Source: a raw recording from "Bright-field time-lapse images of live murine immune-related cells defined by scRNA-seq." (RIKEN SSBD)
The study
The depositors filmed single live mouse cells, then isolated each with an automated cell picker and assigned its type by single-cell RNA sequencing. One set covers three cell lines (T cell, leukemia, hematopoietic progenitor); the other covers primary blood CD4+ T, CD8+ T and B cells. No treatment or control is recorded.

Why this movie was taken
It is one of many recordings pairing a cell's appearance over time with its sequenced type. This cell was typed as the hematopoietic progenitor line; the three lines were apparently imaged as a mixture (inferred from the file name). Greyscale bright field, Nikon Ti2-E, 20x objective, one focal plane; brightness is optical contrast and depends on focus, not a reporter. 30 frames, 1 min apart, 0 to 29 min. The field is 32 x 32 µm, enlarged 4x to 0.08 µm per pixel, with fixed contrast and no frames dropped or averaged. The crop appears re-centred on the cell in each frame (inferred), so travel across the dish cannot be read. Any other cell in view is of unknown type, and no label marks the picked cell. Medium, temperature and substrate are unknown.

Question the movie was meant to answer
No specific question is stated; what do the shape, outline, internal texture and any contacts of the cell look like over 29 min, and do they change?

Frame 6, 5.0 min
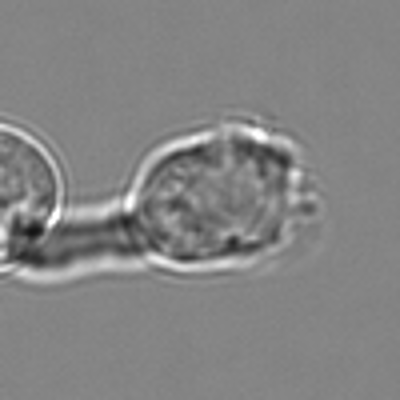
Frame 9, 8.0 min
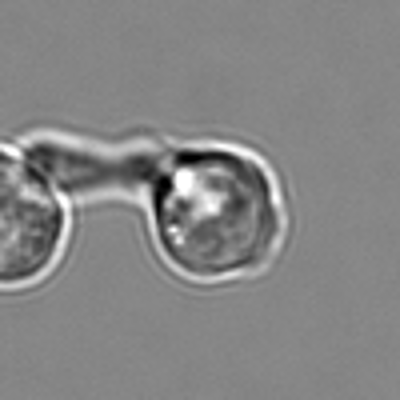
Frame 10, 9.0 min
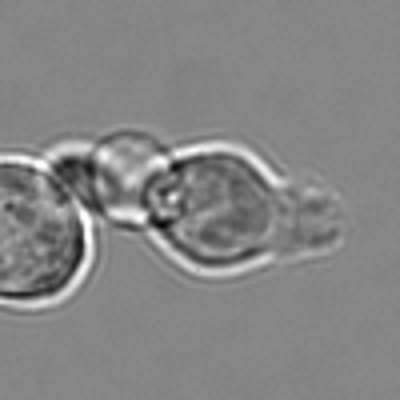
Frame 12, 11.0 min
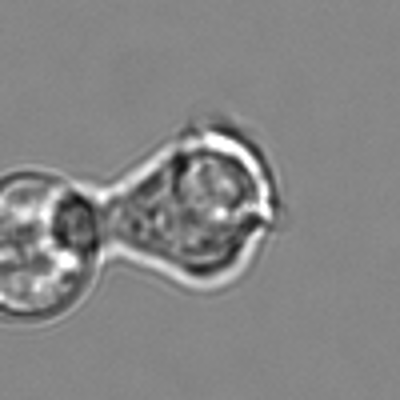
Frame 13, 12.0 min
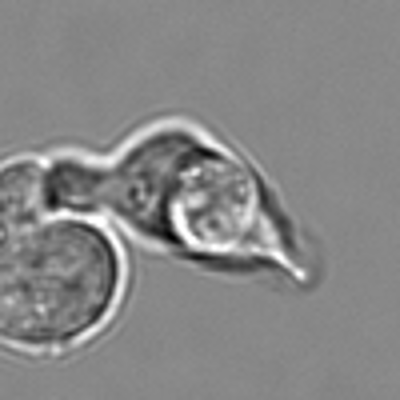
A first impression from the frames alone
A round bulge at the neck and a new front appear together just after the cell rounds up, then the arm halves. Seen: the cell is round with strong dark and bright patches at the neck at 8 min, and a faint line diverges from the arm beside the neck. At 9 min a nearly complete circle about 6 µm across, with reversed edge contrast, sits there, while a ruffled front appears at the opposite pole. By 10 min the circle is gone and the arm is about half as long. Established: blebs generally expand in seconds to tens of seconds and retract over about one to two minutes, driven by cortical pressure. Inference: rounding may load pressure that is released at both poles, with the rear bulge then absorbed to shorten the tail. The line at 8 min could be its beginning. A small separate body drifting over the arm is the main alternative.

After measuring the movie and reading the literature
Cell's tail balls up, then becomes shorter
In one frame of one movie a rounded lobe lies on the tail that joins a crawling blood cell to its neighbour, and a minute later the tail is about half as long; the lobe is probably the tail itself being drawn in, though a passing particle is not excluded and nothing shows pressure bursting out at both ends.

The deciding tests cannot be run here: continuity of the lobe with the tail needs a z-stack or membrane label, and coupling of the two poles needs frames every second or two and more than one event. What follows is 1 event in 1 cell.

A polarised cell crawls with a ruffled front while its tail, a stout arm, stays attached to a round neighbour. At 8 min the body is round and smooth, with dark and bright patches by the neck. At 9 min a lobe 6-7.5 um across, dark at the edge and bright inside, lies on the arm; it is absent a minute before and after. The free arm falls from about 5 to about 2.5 um, with every width cut-off used. These parts are seen.

The front is not new: it shows ruffles or a point in 6 of 6 earlier frames (3-8). The shortening is temporary, for a long tail returns within minutes. Of four episodes with a reversed-contrast lobe on or beside the tail, two are followed by a shorter tail, one is not and one is unclear. So a general sequence of lobe then shortening is not established.

Reversed edge contrast also marks the front in frames 12-16 and the neighbour in frames 27-30, so it need not mean a special structure. Under the lobe the arm's dark core is gone, which favours a tail that has itself contracted, folded or lifted; but a strong lower rim remains, as an intact arm under a particle might give. Retraction of the tail by RhoA and myosin is established in mouse neutrophils, the nearest paper opened. Only the one-frame lobe would be new. A true bleb is possible, though in Dictyostelium blebs avoid the uropod flanks.

A passing particle is a real rival. The detector found unattached objects in 2 of 180 frames and none in this movie, but by eye other movies hold further faint spheres it missed. I raised this rival to 22%.

Could processing have made it? Re-centring moves the whole field and cannot make a ring on one arm; fixed contrast, bicubic enlargement and no averaging cannot either, though enlargement limits what rims can be separated. Single-plane imaging could make a lifted tail look like a new lobe, and that is the favoured reading.

No tailed cell occurs in 5 of 5 other movies. No paper accompanies the record, and the polarised cell's type is uncertain.

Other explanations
1. True bleb from arm or neck (22%, part of the 68%). For: smooth, round, sparse texture, present in one frame, and bleb growth takes tens of seconds. Against: 6-7.5 um is as wide as the arm or wider; expansion not seen; Dictyostelium blebs do not nucleate on the uropod flanks despite concavity.
2. Separate small body over the arm (22%, raised after the re-check). For: unattached bodies do appear in the dataset for single frames. The detector flagged 2 of 180 frames (plate13_53 frame 3, cell-sized and reversed in contrast; plate1_28 frame 28, small). By eye there are several small spheres in plate1_28 frame 28 and faint ones in plate3_80 frames 10, 11, 12 and 17, which the detector missed. The lower arm rim may continue under the lobe. Against: 0 of 30 main frames flagged; most of those spheres look smaller; landing on the arm in the minute it shortens needs coincidence; the arm's dark core is not seen through.
3. Part of the neighbour, or another cause (10%). For: the neighbour overlaps the arm in later frames. Against: its outline is smooth in frame 10 with the lobe outside it.
4. The first reader's paired pressure release (5%, a subset of rival 1). For: the order of events in 1 sequence. Against: front already present in 6 of 6 earlier frames; the frame 20-22 episode has rear lobe and tail loss without clear prior rounding and with a smooth front; no pressure or myosin measure.
5. Display or processing artefact (<3%). See the full report.

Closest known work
Nearest: PMC3808352 (opened, passages): mouse neutrophils shorten the tail by RhoA and myosin driven uropod retraction. Same: tail retraction in a mouse leukocyte. Left as new: at most a one-frame lobe on the tail before shortening, in 1 event.
PMC4598863 (opened, passages): rear blebs in Dictyostelium under agar, small and rare in controls (5.66 um2), large and frequent without formin A (19.66 um2), matching slower movement. Same: blebs at a contractile rear. Differs: species, confinement, mutant enhancement, no tail tethered to a neighbour; the lobe here is about 28-44 um2 from its diameter.
PMC2808253 (opened, passages): T cells switch from lamellipodium and uropod to blebbing after microtubule loss through Rho/ROCK. Differs: drug treated, no rear lobe before shortening in the passages read.
PMC2794375 (opened, passages): cultured human CD34+ cells form a leading edge and a uropod. Same: polarised blood progenitor. Differs: marker study.
PMC5532237 (opened, passages): blebs favour concave membrane but not the uropod flanks; speaks against a neck bleb.
PMC9337749 (opened, passages): review; bleb growth over tens of seconds, and front bleb inflation with retraction of the back.
PMC7028084 (opened, passages): blebs in Arp3-depleted mouse T cells, frequently at the leading edge. Differs in treatment and position.

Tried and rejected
Whole-frame focus jump: rejected, since neighbour, arm and body keep mostly bright-first rims in frame 10. Repeated or spliced frames: no sign in frame differences (13.3 for frames 9 to 10, 11.6 for 10 to 11, movie range 11.4-24.9). Faint-sheet area for the front: dominated by halos, discarded. Gain-4 view for faint drifting bodies: background saturated, uninformative. Unattached-object detector: finds bold objects but misses faint spheres visible by eye, so its zero in this movie is weak. Rim-continuity test under the lobe: mixed. Search on defocus contrast inversion found nothing relevant, so the optical argument rests on comparison inside the movie and general knowledge.

